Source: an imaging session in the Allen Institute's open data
# Cells that fire in the lulls, and a film that seems to slide across the cortex

In this patch of mouse visual cortex, eleven cells out of 528 worked against the crowd. When a film drove their neighbours, they fell quiet. When it left the neighbours idle, they fired, often for seconds. They did so across dozens of films, and most lay near the top of the cortex.

The crowd held a second surprise. Over 27 minutes of one film played again and again, its total activity stayed level while the set of cells answering each moment changed greatly. This resembles the cortex rewriting its code. Yet the change was shared across depths, could come and go within a minute, and came with signs of a sideways displacement of the activity pattern. A likely contributor is that the image moved on the retina, though the eye was not measured.

## The circuit and the experiment

Primary visual cortex holds a map of the visual field. Its layer 2/3 pyramidal cells combine input from layer 4, from each other and from other areas, and send the result on to higher visual areas. Each responds to particular features within a small part of the scene, its receptive field. Inhibitory cells keep most of them silent most of the time.

Here a female mouse, 109 days old, carried the calcium indicator GCaMP6f in upper-layer excitatory cells of the Cux2 line. A two-photon microscope imaged eight stacked planes, each 400 µm square, at nominal depths of 75 to 250 µm, about 9.5 times a second. The planes held 528 clearly active cell bodies, counting cells seen twice only once. Calcium transients probably reflect mostly bursts, so "firing" and "activity" below omit many single spikes.

The mouse watched 76 minutes of natural films, with no task or reward. Fifty-five played once each, and midway one 81-second film played 20 times in a row. The films themselves and measurements of the eye were not available, so nothing here directly ties a response to a visual feature or a direction of gaze.

The mouse ran for 97% of the time, at a median 36 cm/s, and covered about 1.6 km. This is therefore a portrait of cortex during sustained running. All measurements come from this one session, and other work is marked as such.

## Two ways to answer a film

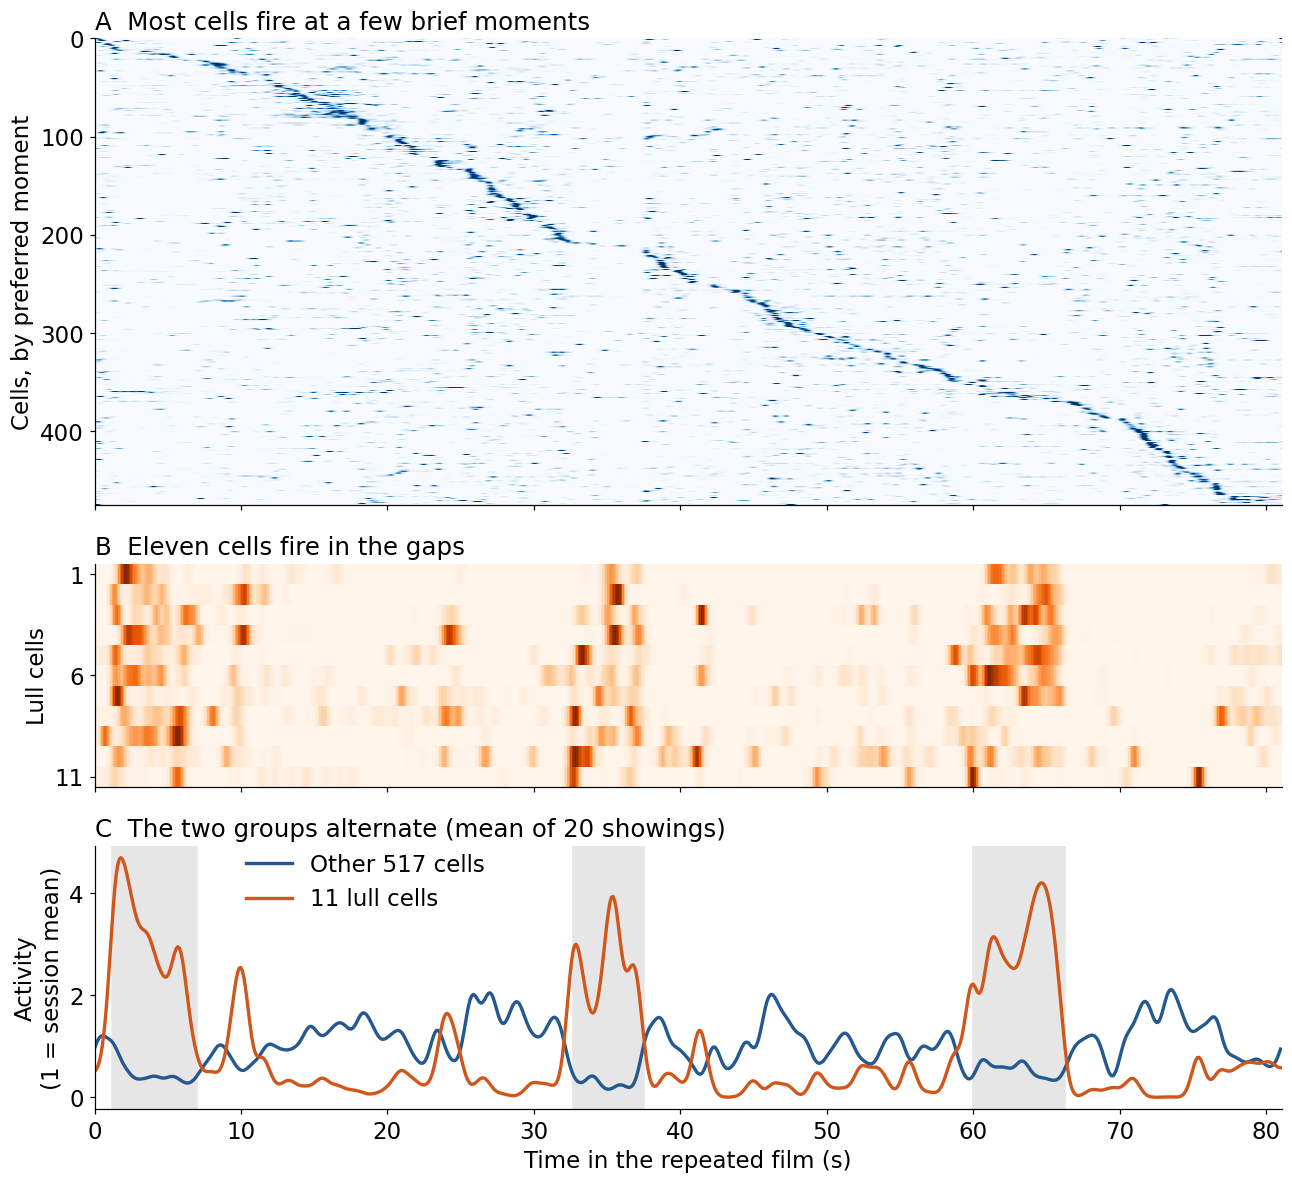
### 1. Most cells speak briefly and with changing partners

The median cell produced 1.3 transients a minute, and about 3% of cells were active at any instant. Even so, 92% followed the repeated film more closely than chance allows. A typical responsive cell had two preferred moments, each about half a second long. These moments covered most of the film (panel A, where cells are ordered by odd showings and drawn from even ones).

Single cells were unreliable: one showing's response correlated with another's at a median of only 0.10. Together they were informative. Half a second of population activity identified the place in the film, to within about half a second, 75% of the time, against 2% by chance.

Partnerships were loose. Pairs that answered the repeated film very similarly, with correlations above 0.5, correlated at only 0.025 during the other films, against 0.004 for all pairs. Such partners lay no closer together than other cells. Probably each cell needs its own combination of features, and two cells that share one scene seldom share the next.

### 2. Eleven cells fill the silences

During the films shown once, 315 cells rose and fell significantly with the rest of the population. Eleven, or 2%, did significantly the opposite. I will call them lull cells.

The repeated film gave an independent test, since it played no part in picking them. All eleven again opposed the population, and all ranked among the 16 most opposed cells. They were about seven times as active in the quietest fifth of population activity as in the busiest fifth. Three stretches of five to six seconds, picked by eye and shaded in panel C, made up 21% of the film. These held 61% of the lull cells' activity and 9% of everyone else's.

The film set this alternation. Averaged over showings, the two groups' time courses correlated at −0.70. Their departures from those averages on single showings were unrelated, at −0.01. A population that happened to be quieter than usual did not produce extra lull-cell firing. This argues against a strong seesaw driven by the imaged neighbours, and favours an input that depends on the picture.

Running did not explain it. The mouse ran at 29 cm/s during the three lulls and 30 cm/s outside them, and the opposition held within a narrow band of speeds. Nor did it arise from correcting for the glow of the surrounding axons and dendrites, the neuropil. All eleven cells opposed the population in their raw fluorescence too.

Other work offers a possible mechanism. About 1–5% of visual neurons have long been described as "suppressed by contrast". In mouse visual cortex, inhibitory VIP cells respond to weak contrast and are suppressed by strong contrast, while inhibitory somatostatin cells prefer strong contrast. Layer 2/3 of the Cux2 line also contains many pyramidal cells that prefer weak contrast, and running enhances their responses (Millman and colleagues, eLife, 2020). My guess is that the lulls are stretches with little contrast or motion in this part of the visual field. Somatostatin inhibition would then relax and release the lull cells. Faster running did not boost the group here, however: it was at 1.2 times its usual level for a scene at 5–20 cm/s, and 0.9 above 35 cm/s.

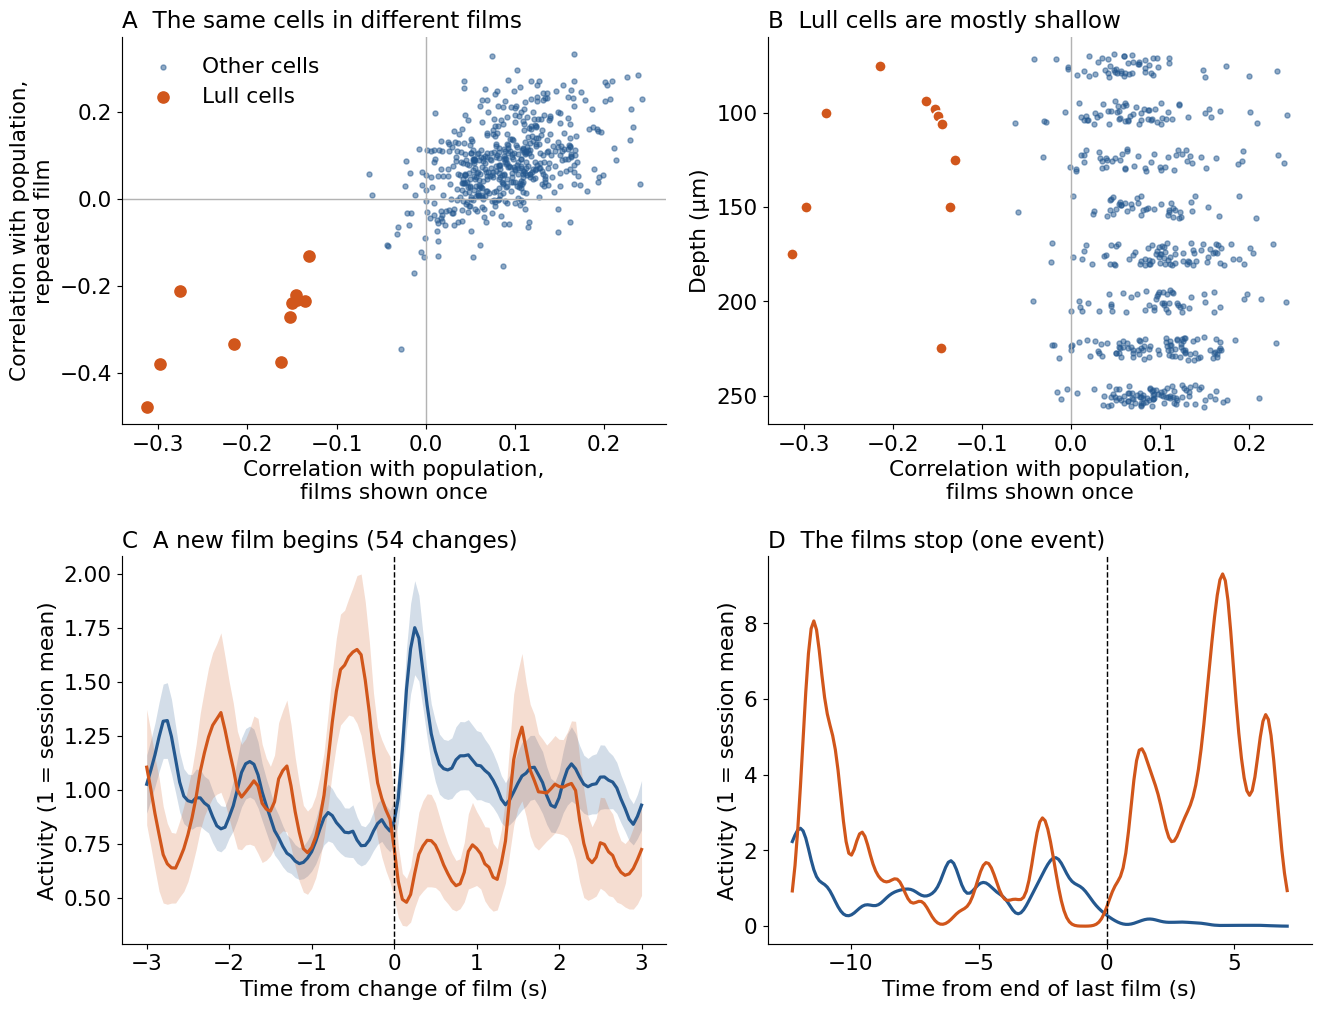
### 3. Lull cells are shallow, busy and slow

Lull cells stood apart from the main cloud of cells (panel A). Nine of the eleven lay at 150 µm or shallower, compared with 40% of other cells (p = 0.009), and five lay in the plane at 100 µm (panel B). They formed no cluster sideways, lying a median 211 µm apart.

They produced 3.8 transients a minute, three times the usual rate. This is striking because their shallow neighbours were the quietest cells recorded: 0.7 a minute at 75–100 µm, against 1.4 deeper down, though weaker signals near the surface may exaggerate that gap. Being busy did not itself make a lull cell. The 56 other cells with comparably high rates tended to follow the crowd.

Their signals also lingered, taking a median 0.28 s to fall by half from a peak, against 0.18 s for the population and 0.19 s for those other busy cells. Lull cells correlated with each other at 0.11 on average, against 0.008 for other pairs. Seven formed a core, and four were only loosely attached.

The oddest lay at 75 µm. It had the largest outline in the recording, over twice the median area, with several thick dendrites spreading sideways. Its signal took about 0.9 s to halve. It looks unlike its neighbours, and could be a displaced pyramidal cell or a stray labelled interneuron.

The group might be a distinct excitatory type at the top of layer 2, given to prolonged firing. That is a guess. A few members, including the giant, were bright through the centre of the cell body, which can signal too much indicator and would slow their signals. That could explain the lingering, but hardly a repeatable preference for the same quiet scenes.

### 4. Beginnings and endings push the groups apart

When one film gave way to a new one, the main population answered with a brief burst peaking at 0.25 s (panel C). Across 54 changes, its activity between 0.1 and 0.4 s averaged 1.6 times the session mean, up from 0.9 beforehand. Few cells carried each burst: 1.9% began a transient within half a second, against a background of 1.2%. Lull cells dropped to 0.64 of their mean during the first second. An abrupt new picture thus excites the crowd and suppresses the lull cells, as expected if visual drive inhibits them.

When the last film ended, the roles reversed (panel D). Over the remaining seven seconds the main population's transients fell to 6% of their mean, lower than in any equally long stretch of film, although the neuropil did not dim. The lull cells rose to 4.2 times their mean. Seven fired at length, starting between 0.3 and 4.2 s after the end. These staggered starts suggest gradual release from suppression more than a sharp response to the ending. It happened only once, however, and the mouse was slowing at the time.

The start of the session did not mirror this. In the 7.5 seconds before any film, the main population was above its mean and the lull cells a little below theirs, at about the level they kept for the next five minutes. The absence of a film may therefore not be enough to drive them. But this too was a single event, just as imaging began, and what the screen showed before and after the films is not documented. The first ten seconds of film then drove the crowd to over three times its mean and almost silenced the lull cells.

## The same film, a different pattern

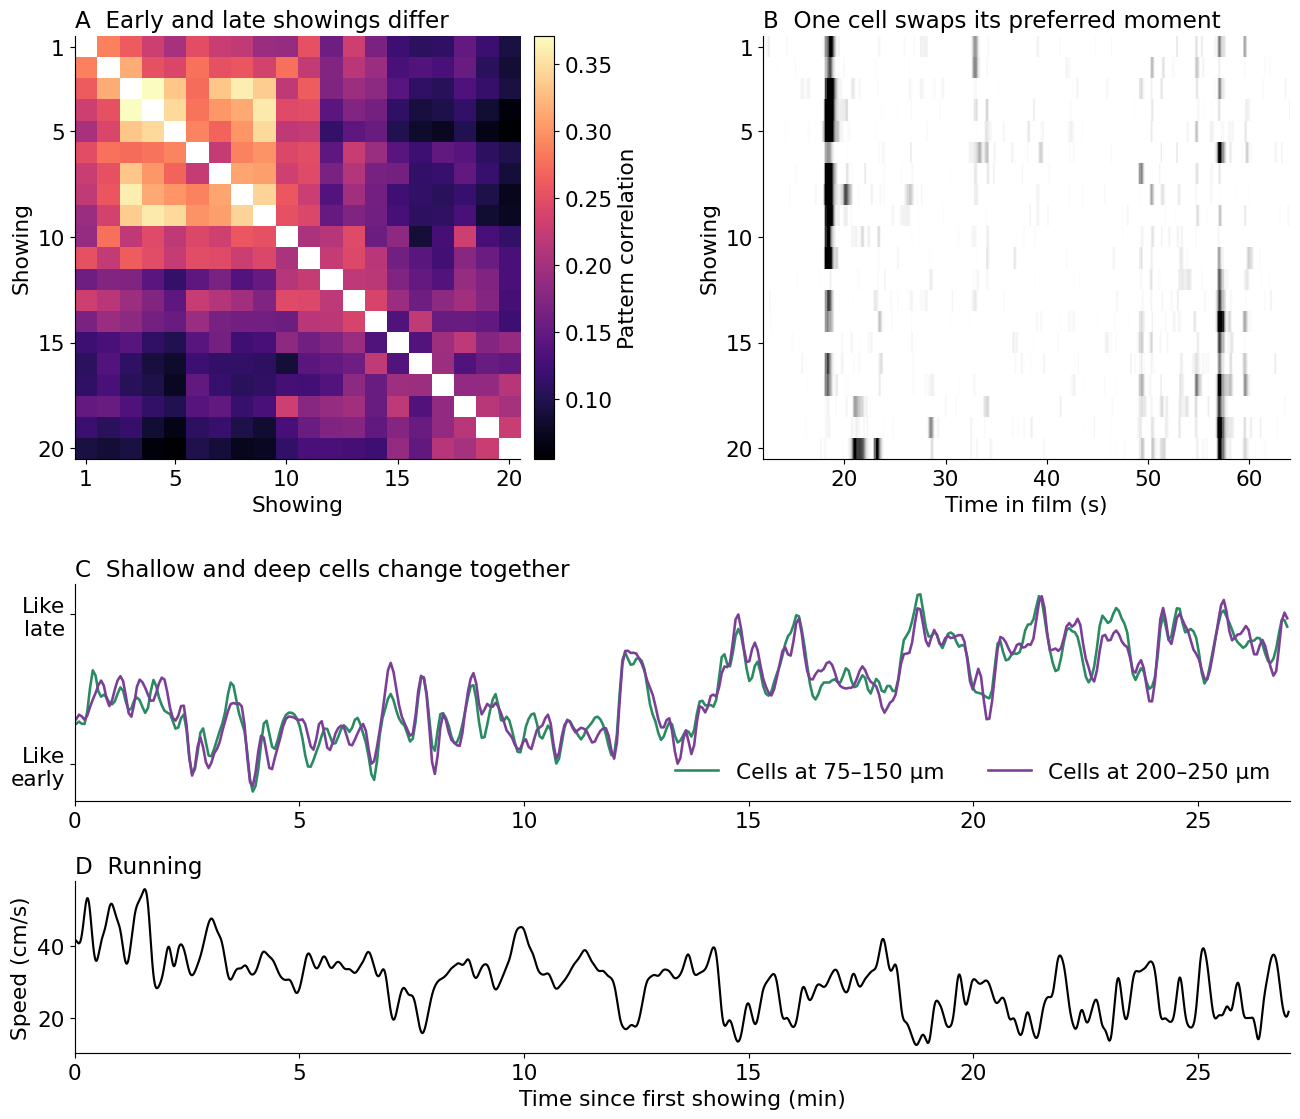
### 5. The amount of activity holds while the pattern changes

Repetition did not tire this circuit. Activity in the last six showings was 98% of that in the first six. The first showing drew no more than the others, and the films shown once drew no more than the repeated one.

Which cells fired at each moment did change. Population patterns correlated at 0.25 between consecutive showings, but at 0.11 between showings 20 minutes or more apart (panel A). A readout built on the first six showings placed 76% of moments correctly in an early showing it had not seen, and 38% in the last six. Rebuilt from late showings, it recovered to 64%. The film was still represented, though differently and less reliably: consecutive showings correlated at 0.32 early on and 0.20 near the end.

The unit of change was the single response, more than the cell. Of 989 recurring responses, 141 faded significantly and 53 grew, an imbalance that may only reflect early responses being easier to detect. Among 32 cells with at least two changing responses, 11 had one fade while another grew. The cell in panel B lost most of its response at 18 s after the eleventh showing, while one at 57 s strengthened. Two responses of the same cell varied together scarcely more than responses of different cells, at 0.03 against 0.02. What reached the cells seems to have changed more than their excitability did. Other work found similarly independent changes in single responses over weeks (Xia and colleagues, Nature Communications, 2021).

The microscope's focus appeared to drift substantially through the first half of the session, and it affected how strong individual cells looked. But about three-quarters of its travel during this film was over by the ninth showing, and the pattern went on changing afterwards. The loss of similarity was also just as large in the half of the cells whose resting brightness was steadiest. A focus change cannot readily strengthen one response of a cell while weakening another.

### 6. Shallow and deep cells move back and forth together

The change was no steady march. Panel C tracks how far activity resembled the early or the late pattern, separately for shallow and deep cells. The two sets share no cells, yet their fluctuations within a showing, in steps of about four seconds, correlated at 0.68. Mismatched showings gave at most 0.15, and brief wobbles of focus were almost unrelated to the swings, at 0.07.

These swings followed behaviour. The mouse slowed from 36 cm/s in the first six showings to 24 cm/s in the last six. Within a showing, slower running went with a more "late" pattern (correlation with speed −0.44). Around minute 12 the mouse slowed and the population jumped to the late pattern in about five seconds. When it sped up half a minute later, the population returned. Lasting synaptic change would not be expected to undo itself so promptly.

Speed had little effect on the amount of activity, which was 1.08 times the usual level for a scene at 5–20 cm/s and 0.96 above 35 cm/s. Only the rare full stops, 38 seconds in all, roughly halved it.

Speed was also not the whole cause. Between moments of equally fast running, similarity still fell by more than half with time. Something shared across these depths was changing, linked to running but with a slow trend of its own. Behavioural state is known to contribute to apparent drift in other Allen Institute recordings (Sadeh and Clopath, eLife, 2022). The last finding suggests a route by which it may have acted here.

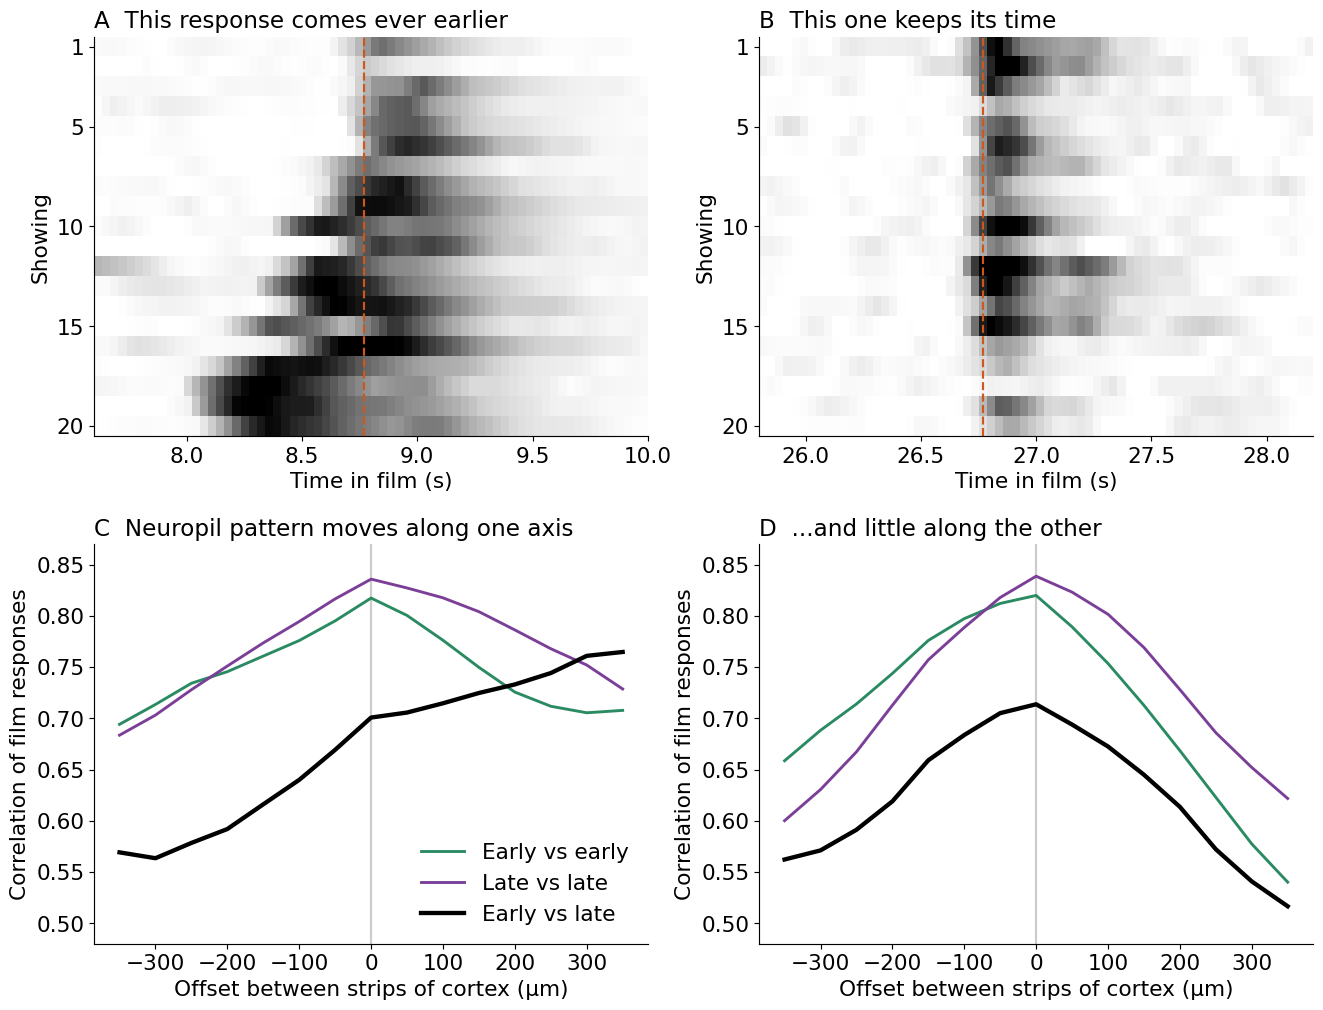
### 7. Responses shift in time and across the cortex

Some responses changed their timing, most clearly near the ninth second of the film. There the population responded 0.52 s earlier in late showings than in early ones. Four clear examples, scattered across the field from 125 to 250 µm deep, each advanced by between 0.54 and 0.58 s. Panel A shows one.

This could pass for learned anticipation. But the same cell's response at 44 s came 0.18 s later with repetition. Its advance at nine seconds also waxed and waned, tending to be greater on showings when the mouse had just run slowly (correlation 0.4 to 0.5 after removing the trend). Nor was it a clock error. Over the whole film, early and late responses lined up to about 0.01 s, and many kept their time exactly (panel B).

A displaced image would produce this mixture. A slowly moving edge would reach a receptive field sooner or later, depending on its direction. An abrupt change of the whole picture would arrive at the same time as before.

That idea makes a further prediction. Because the cortex maps the retina, the pattern of activity should move across the tissue. The neuropil, which pools many cells and their inputs, allows a test. Among early showings, or among late ones, each strip of cortex best matched itself. But between early and late showings the match was lopsided (panel C). A strip's early response correlated at 0.76 with the late response of tissue 300 µm away in one direction, and at only 0.56 in the opposite direction. The advantage over the same place, at 0.70, was small and uncertain, so this shows the direction of a shift more firmly than its size. Along the perpendicular axis the best match stayed in place (panel D). The tissue itself cannot have moved so far, since the cells stayed in view.

The slope of activity across the field puts the displacement at roughly 120–170 µm, and noise tends to shrink that figure. From showing to showing, this estimate tracked the main change in the cells' pattern with a correlation of 0.95, or 0.83 after removing the trend. The brief swings within a showing displaced the neuropil's pattern the same way, which slow focus drift could not do. The displacement appeared in both shallow and deep planes. It was not significant in the sparser signals of cell bodies, however, and showed clearly in only two of the film's three thirds. It accounted for at most about a fifth of the early-to-late difference in the neuropil's average response.

The most economical explanation for these shifts is that the eye's resting position changed with the mouse's effort or arousal, giving each cell a different part of the film. This remains an inference. Changes in pupil size or eyelid position, and some real plasticity, may contribute. It also need not apply to drift over weeks, where Xia and colleagues, citing earlier work, note that eye movements had limited impact.

## What this circuit appears to do

During running, this piece of layer 2/3 reports a film through brief bursts in an ever-changing few percent of its cells. A small, mostly superficial group stays active when those reports run out, and so could tell other areas that little is happening in this part of the scene.

The broad alternation was more stable than the detail. The crowd's cell-by-cell pattern lost more than half its similarity in 20 minutes, perhaps in part because it depends on exactly where the image falls. Summed activity lost only about a quarter, in the crowd and the lull cells alike, and the two groups stayed opposed before, during and after that change. For studies of learning the lesson is direct: a cell can acquire a new preferred moment, or answer half a second sooner, for reasons that may have nothing to do with learning.

